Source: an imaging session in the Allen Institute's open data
# The fastest motion favours the lower cells: the upper visual cortex of a mouse that hardly stopped running

Two groups of excitatory neurons, one lying about a tenth of a millimetre beneath the other, gave very different accounts of the same fast-moving stripes. The lower group stayed active for as long as the stripes moved. The upper group, taken as a whole, stayed quiet, and a few of its cells fired hard when they vanished. Slow stripes excited both.

The mouse added something of its own. It ran about a kilometre during the hour, braking and restarting all the way, and it usually sped up when slow stripes appeared, most of all early on and when they moved up or down. A small band of cells marked its restarts. About half of them were among the few cells that kept the cortex busy when there was nothing to see, and strong visual patterns turned them down.

## The circuit and the experiment

In primary visual cortex (V1), signals from the eye arrive through the thalamus, mainly in layer 4, and pass up to the pyramidal cells of layer 2/3, which send them on to other cortical areas. Layer 2/3 is not uniform. Its lower cells receive more input from layer 4, while its upper cells draw a larger share from within their own layer (Weiler and colleagues, 2022, Cerebral Cortex). Inhibitory cells set the gain. Somatostatin cells inhibit pyramidal cells, and VIP cells release them by inhibiting the somatostatin cells.

In this four-month-old female, the calcium indicator GCaMP6f was made by Cux2 neurons, the excitatory cells of layers 2/3 and 4. Eight planes, each 400 µm square, were imaged together 9.5 times a second at nominal depths of 75 to 250 µm. They held 947 cell bodies, with those apparently seen twice counted once. "Upper" below means the 427 cells at 75–150 µm, and "lower" the 276 at 225–250 µm. Activity is given as ΔF/F, the percentage rise of fluorescence over baseline.

The mouse had no task. Head-fixed on a disc, it watched drifting stripes (gratings) in eight directions, each shown for two seconds with one second of grey between. Four 14-minute blocks alternated between varying contrast (5–80%, at 1 Hz) and varying drift rate (1–15 Hz, or 25–375 degrees per second, at 80% contrast). Of the 1,120 trials, 29 were blank. Six minutes of plain grey divided the session in half.

The basic visual responses were sound. Activity depended on which grating was shown in 92% of cells. In 45%, called strongly driven here, the best grating also raised activity at least 20% ΔF/F above blank. The population identified the direction on 85% of held-out trials at just 5% contrast (chance is 12.5%), and almost without error from 20% upward. All measurements below come from this one session. Inhibitory cells were not recorded, so the mechanisms are inferences.

## 1. Cells that prefer very fast motion gather at the bottom

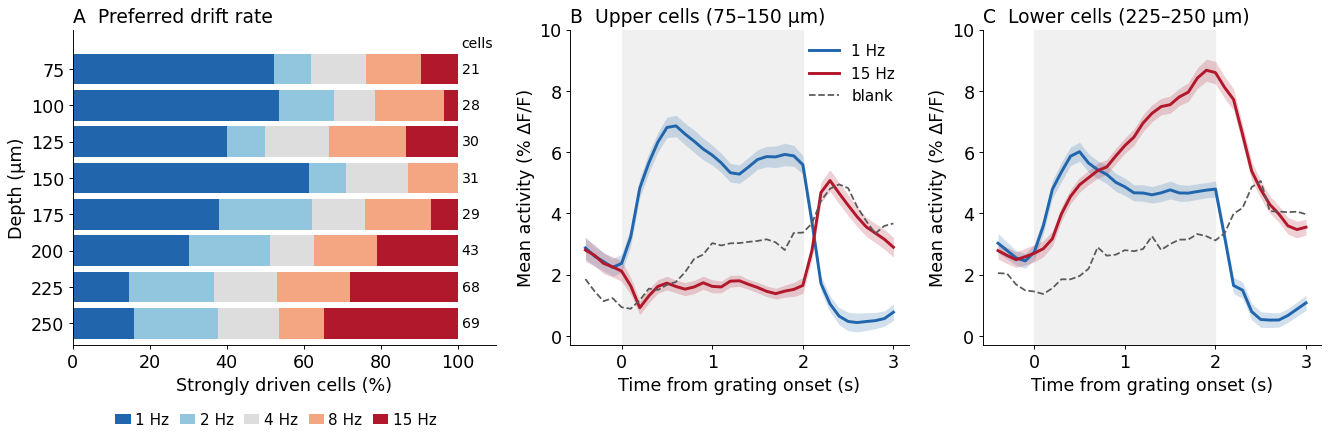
Among upper cells strongly driven in the drift-rate blocks, 52% preferred the slowest rate and only 6% the fastest (110 cells; panel A). Among lower cells, 15% preferred the slowest and 31% the fastest (137 cells). Preference barely changed from 75 to 150 µm. Then the share preferring 15 Hz climbed through 7%, 21%, 28% and 35% at 175, 200, 225 and 250 µm, four planes imaged with the same laser beam. The share preferring 8 Hz was about a sixth in both tiers.

The lower tier added a fast channel without giving up the slow one. A 1 Hz grating strongly excited similar fractions of all cells above and below, 20% and 24%. A 15 Hz grating strongly excited 7% above and 26% below. The lower cells that preferred 15 Hz were specialists, whose best response at 1 Hz was typically a tenth as large.

The difference appeared in both drift-rate blocks, at low and high running speeds, in bright and dim cells, and across the field. It was also specific to drift rate, since contrast preference did not change with depth. Fast motion was not lost on the way up: 200 upper cells still identified the direction of a 15 Hz grating on 85% of trials, against virtually 100% for 200 lower cells.

Other work shows that V1 favours slower rates than its thalamic input does, at least under anaesthesia (Camillo and colleagues, 2020, Frontiers in Neuroscience), and that superficial layers hold more slow-preferring cells than deep ones (Muzzu and Saleem, 2021, Cell Reports). This session places a steep part of that change within about 75 µm of tissue. Probably the lower cells sit close enough to the thalamic and layer 4 input to inherit its speed, and each further synapse filters some away. Some of them may belong to the top of layer 4, as the border was not identified.

## 2. A few cells, mostly upper ones, answer the end of fast motion

Upper cells averaged 5.9% ΔF/F during 1 Hz gratings but only 1.6% during 15 Hz gratings, no more than on blank trials (2.6%; panel B). Lower cells averaged 5.0% and 6.4% (panel C). When a 15 Hz grating ended, the lower cells fell back, while the upper average jumped by 3.3 percentage points within 0.4 seconds. It rose on 95% of those trials, and by nearly as much when the mouse held a steady pace. The end of a slow grating did the reverse, sending both tiers below their blank level.

The jump belonged to a few dedicated cells. About fifteen supplied two thirds of it, and just three supplied half. The rest of the upper tier rose no more than it did on blank trials. Across all depths, 25 cells fired at the end of 8–15 Hz gratings, whereas only three did so after 1 Hz gratings of the same contrast. These offset cells also answered the end of 4 Hz gratings, about three quarters as strongly as 15 Hz. They responded just as strongly on trials not used to identify them, and far more strongly than the tissue around them.

A plausible mechanism is that fast input still recruits inhibition in the upper tier after it has ceased to excite most pyramidal cells there, and that some cells rebound on release. Responses to halted visual flow are known in running mice (Muzzu and Saleem, 2021). A small brightness change from a monitor drawing very fast stripes could also contribute.

One observation does not fit. Blank trials showed a smaller rise, 1.3 points, at the moment a grating would have ended. On the 15 blanks of the drift-rate blocks, it reached the same peak from a higher start (panel B). It came mainly from bursts on 7 of the 29 blanks and hardly involved the offset cells. So few trials cannot distinguish a sense of timing from a display quirk or coincidence.

## 3. Strong contrast lost its advantage the second time round

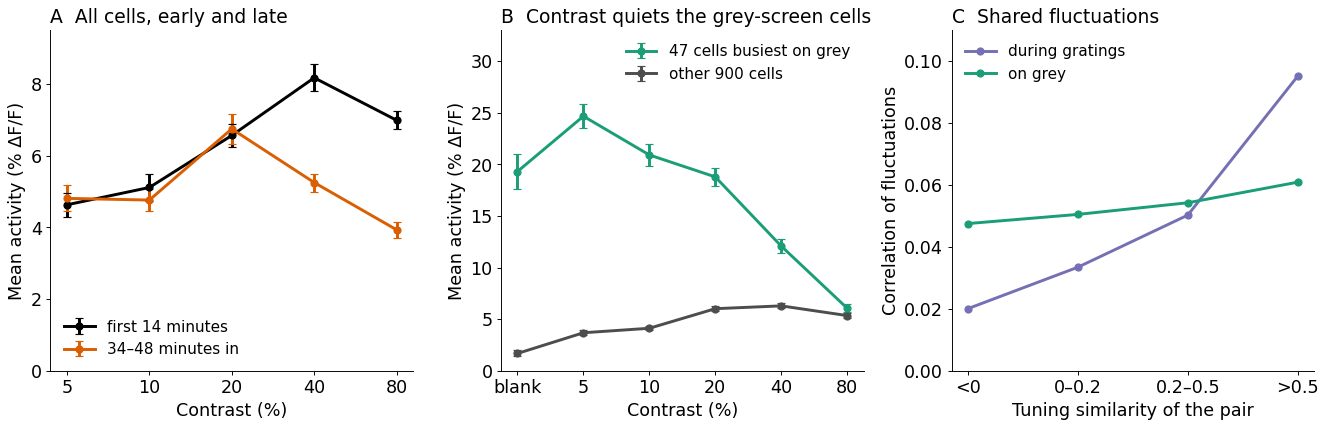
More contrast did not simply mean more activity. In the first 0.3 seconds the population response did grow with every step, from 0.6% ΔF/F at 5% contrast to 3.5% at 80%. By the second half of the presentation, however, 20% contrast sustained more activity than 80% (6.9% against 4.7%). Of 330 cells strongly driven in the contrast blocks, 43% preferred 20% contrast or less.

The curve also changed shape (panel A). In the first block it peaked at 40% contrast. In the repeat, starting 34 minutes in, it peaked at 20%. Activity during 40–80% gratings had fallen from 7.6% to 4.6% ΔF/F, and it was lower in 87% of cells. Activity during 5–20% gratings was unchanged, at 5.5% and 5.4%. By then, the strongest grating drew less total activity than the faintest.

Fading of the indicator or drift of the focus should have weakened every response. The mouse ran faster in the repeat, 34 against 24 cm/s, but the fall remained at matched speeds. It was not a steady decline either. The one stimulus common to all four blocks, 80% contrast at 1 Hz, gave 7.0%, 5.4%, 3.9% and then 5.4%.

In layer 2/3, VIP cells are known to respond at low contrast and somatostatin cells at high contrast (Millman and colleagues, 2020, eLife). Fast excitation followed by contrast-dependent inhibition would explain the time course within a trial. My guess is that this inhibition strengthened with exposure, or with a shift in arousal, and so cut down only the responses that engaged it. Adaptation of the excitatory inputs that strong gratings recruit could do the same.

## 4. The cells that are active on grey give way to contrast

During the six grey minutes, 48% of cells produced no large calcium transient at all. Just 47 cells, the busiest 5%, accounted for 60% of all the time cells spent active. They were scattered through every depth.

Strong gratings suppressed these cells (panel B). They averaged 19% ΔF/F on blank trials, rose to 25% at the faintest contrast, and sank to 6% at the strongest. The other 900 cells went from 2% on blanks to 5% at the strongest contrast. Of the 47, 44 were more active at 5% contrast than at 80%, compared with 42% of the rest. This handful accounted for about half of the population's decline between 20% and 80% contrast.

The link also ran the other way. Among cells that consistently preferred 40–80% contrast, 53% were silent on grey. Among those that consistently preferred 5–10%, only 21% were, although the two groups were about equally active during the grating blocks.

A grey screen and a faint grating therefore seem to put the circuit in much the same state, and strong contrast hands activity over to other cells. The grey-screen cells may be those that sit closest to threshold while somatostatin inhibition is low, and so have most to lose when it rises.

## 5. Similarly tuned cells fluctuate together, but only weakly so on grey

Responses varied from one repeat to the next, and little of that variation was global. The largest shared pattern, a rise and fall of nearly all cells together, carried 6% of it.

Sharing followed tuning (panel C). Among strongly driven cells more than 30 µm apart sideways, pairs with closely matching stimulus preferences had a trial-to-trial correlation of 0.095. Pairs with unlike preferences had 0.020. On grey, the same two sets of pairs gave 0.061 and 0.048. That gap exceeded chance, but was only about a sixth as wide. It was wider among the 150 strongly driven cells that stayed appreciably active on grey, at 0.068 against 0.033.

Spontaneous activity thus carried only a faint imprint of the groups that gratings assembled, partly because many of their members were silent. Common input and connections between similar cells probably bind these groups, but that coupling can show only when something lifts the cells to threshold.

## 6. A small ensemble marks the restart of running

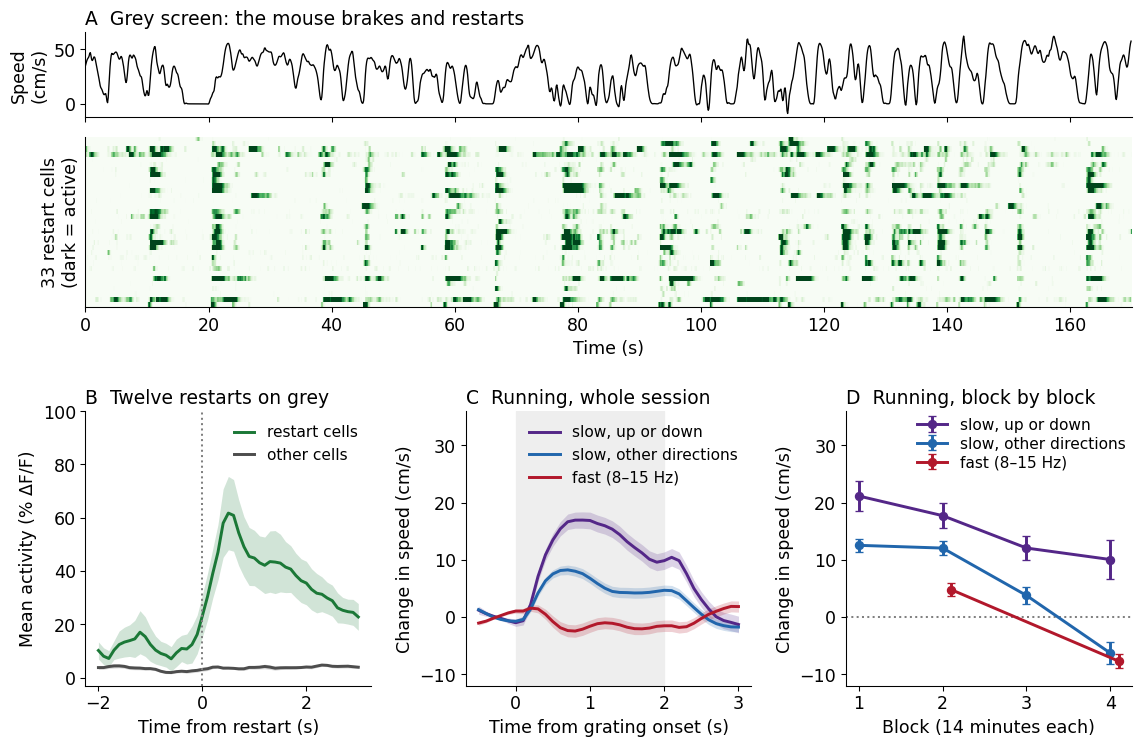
The mouse was moving more than 90% of the time and averaged 28 cm/s. Stillness mattered: on the 41 trials when it stood still, mostly in a few spells, responses to preferred gratings were 57% of their size during running. Pace hardly mattered, except in the first block. Over the session, responses above 40 cm/s were only 5% larger than at 10–25 cm/s.

Changes of pace had cells of their own. The mouse made 177 clear stops, typically a second long. Thirty-three cells, found at every depth, fired as it set off again during the grating blocks, on about half of those occasions. The same cells fired at restarts on the grey screen, which played no part in identifying them (panels A and B). There they rose by 46 percentage points of ΔF/F, against 1.6 for other cells, and peaked half a second after the restart. They missed about a third of those twelve restarts and also burst at some other moments. Their activity was unrelated to speed itself (correlation −0.03) and modestly related to acceleration (0.24).

Their raw brightening was five times that of the surrounding tissue, which argues against a movement artefact. Eighteen of the 33 were among the 47 busiest cells on grey, where cells equally lively in the grating blocks would give four or five. Like that group, they were about half as active or less at 80% contrast as at 5%.

Part of what looks like spontaneous activity here is therefore tied to action. A motor or arousal signal passing through VIP cells would fit both the timing and the contrast dependence. So would an eye movement made as the mouse sets off, and eye position was not available.

## 7. Vertical motion spurred the mouse most, but not these cells

Slow, clearly visible gratings (1–2 Hz, at least 20% contrast) made the mouse accelerate, beginning about 0.2 seconds after onset (panel C). Averaged over the session, upward or downward drift added 16 cm/s and the other six directions added 6.5 cm/s. No reward was recorded.

The reaction changed greatly over the hour (panel D). For vertical drift it waned from 22 to 10 cm/s. For the other directions it reversed, from a gain of about 12 cm/s in the first two blocks to a loss of 6 in the last. Gratings at 8–15 Hz added 5 cm/s in the second block and took away 8 in the last, so that their average was near zero. The excess for vertical motion appeared in all four blocks.

The imaged cells did not share this bias. Vertical motion evoked less mean activity than the other directions, 4.8% against 6.1% ΔF/F. Across drift rates, cells and mouse agreed better: fast gratings drew the least activity overall (3.8%), although they drove the lower cells hard. Among repeats of a given grating, stronger early activity predicted faster running only weakly (correlation about 0.2).

Total activity in this patch of cortex thus does not explain the pull of vertical motion. A subcortical route, perhaps through the superior colliculus or the circuits that stabilise gaze and posture, is a reasonable guess. A particular subset of V1 cells could also carry it.

## 8. A few lower cells briefly escaped their tuning

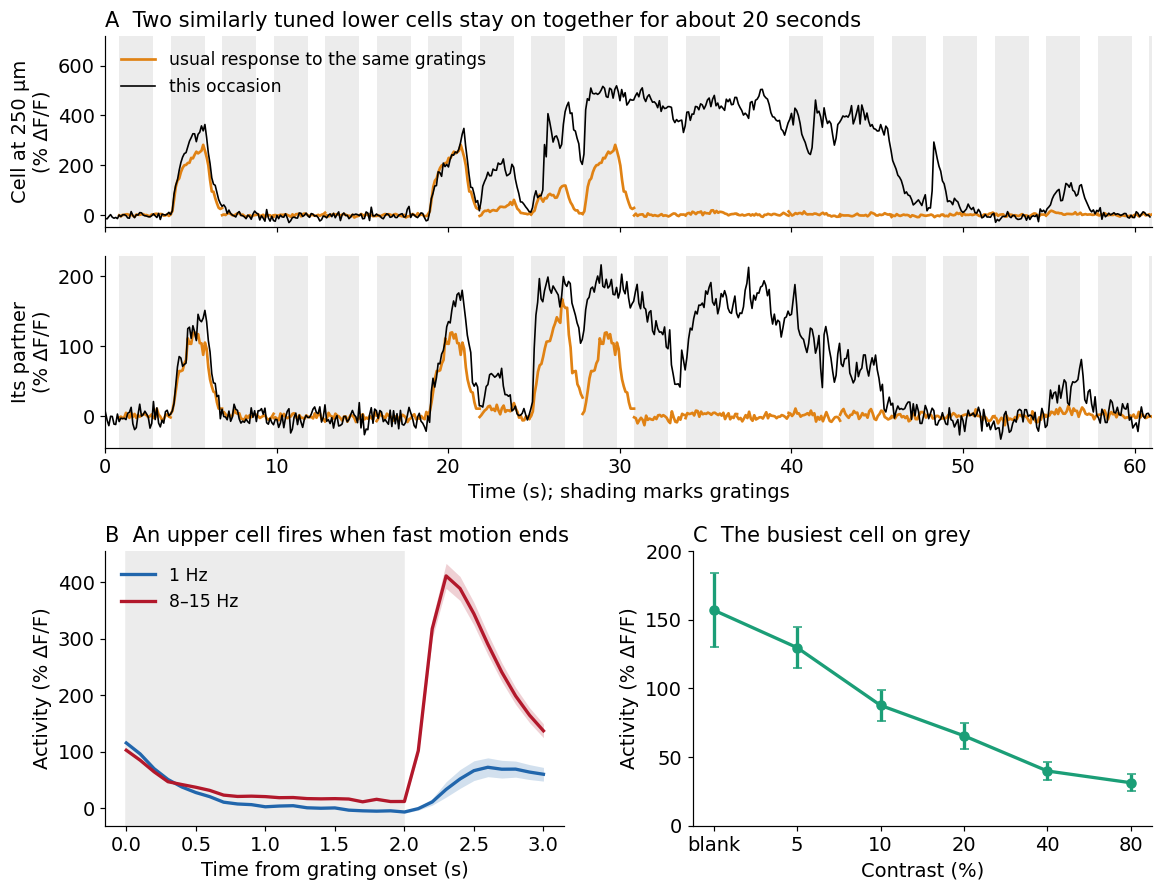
One cell at 250 µm normally answered 15 Hz gratings with a transient lasting about two seconds. Late in the session, the random order gave it four effective gratings in a row. Its responses grew, and it then stayed on for 21 seconds at around 400% ΔF/F, through a blank and four gratings it normally ignored (panel A). None of its other 45 large transients lasted much beyond three seconds.

It had a partner. A cell in the plane above, 140 µm to the side and with almost identical tuning, stayed on for the same 20 seconds, although its other transients all ended within four. The mouse slowed from 33 to 13 cm/s as the episode began.

A third cell stayed on for 17 seconds after three effective gratings in a row. A fourth burst on and off for about 45 seconds with no such trigger, and a fifth stayed on for 17 seconds on the opening grey screen, before any grating had appeared. All five lay in the lower tier and preferred 8 or 15 Hz, though two very active cells higher up also stayed on for more than ten seconds. This mouse line occasionally shows epileptiform events (Steinmetz and colleagues, 2017, eNeuro), but those are widespread, and here no more than about 7% of cells were ever strongly active at once.

Repeated drive may tip some cells into self-sustained firing, and calcium that is slow to clear could outlast their spikes. Neither readily explains why two distant cells stayed on and let go together. My guess is that they shared a lingering input, or belonged to a small group of like-tuned cells that kept one another going.

Two other cells show the circuit's opposing tendencies in pure form. One at 100 µm was nearly silent during fast gratings and fired after 86% of them, peaking at about 400% ΔF/F 0.3 seconds after the end (panel B). One at 200 µm, the busiest cell on grey, lost activity with every step of contrast, from 157% ΔF/F on blanks to 32% at 80% (panel C). Both belong to an excitatory population in visual cortex, and both were most active when the screen was empty.

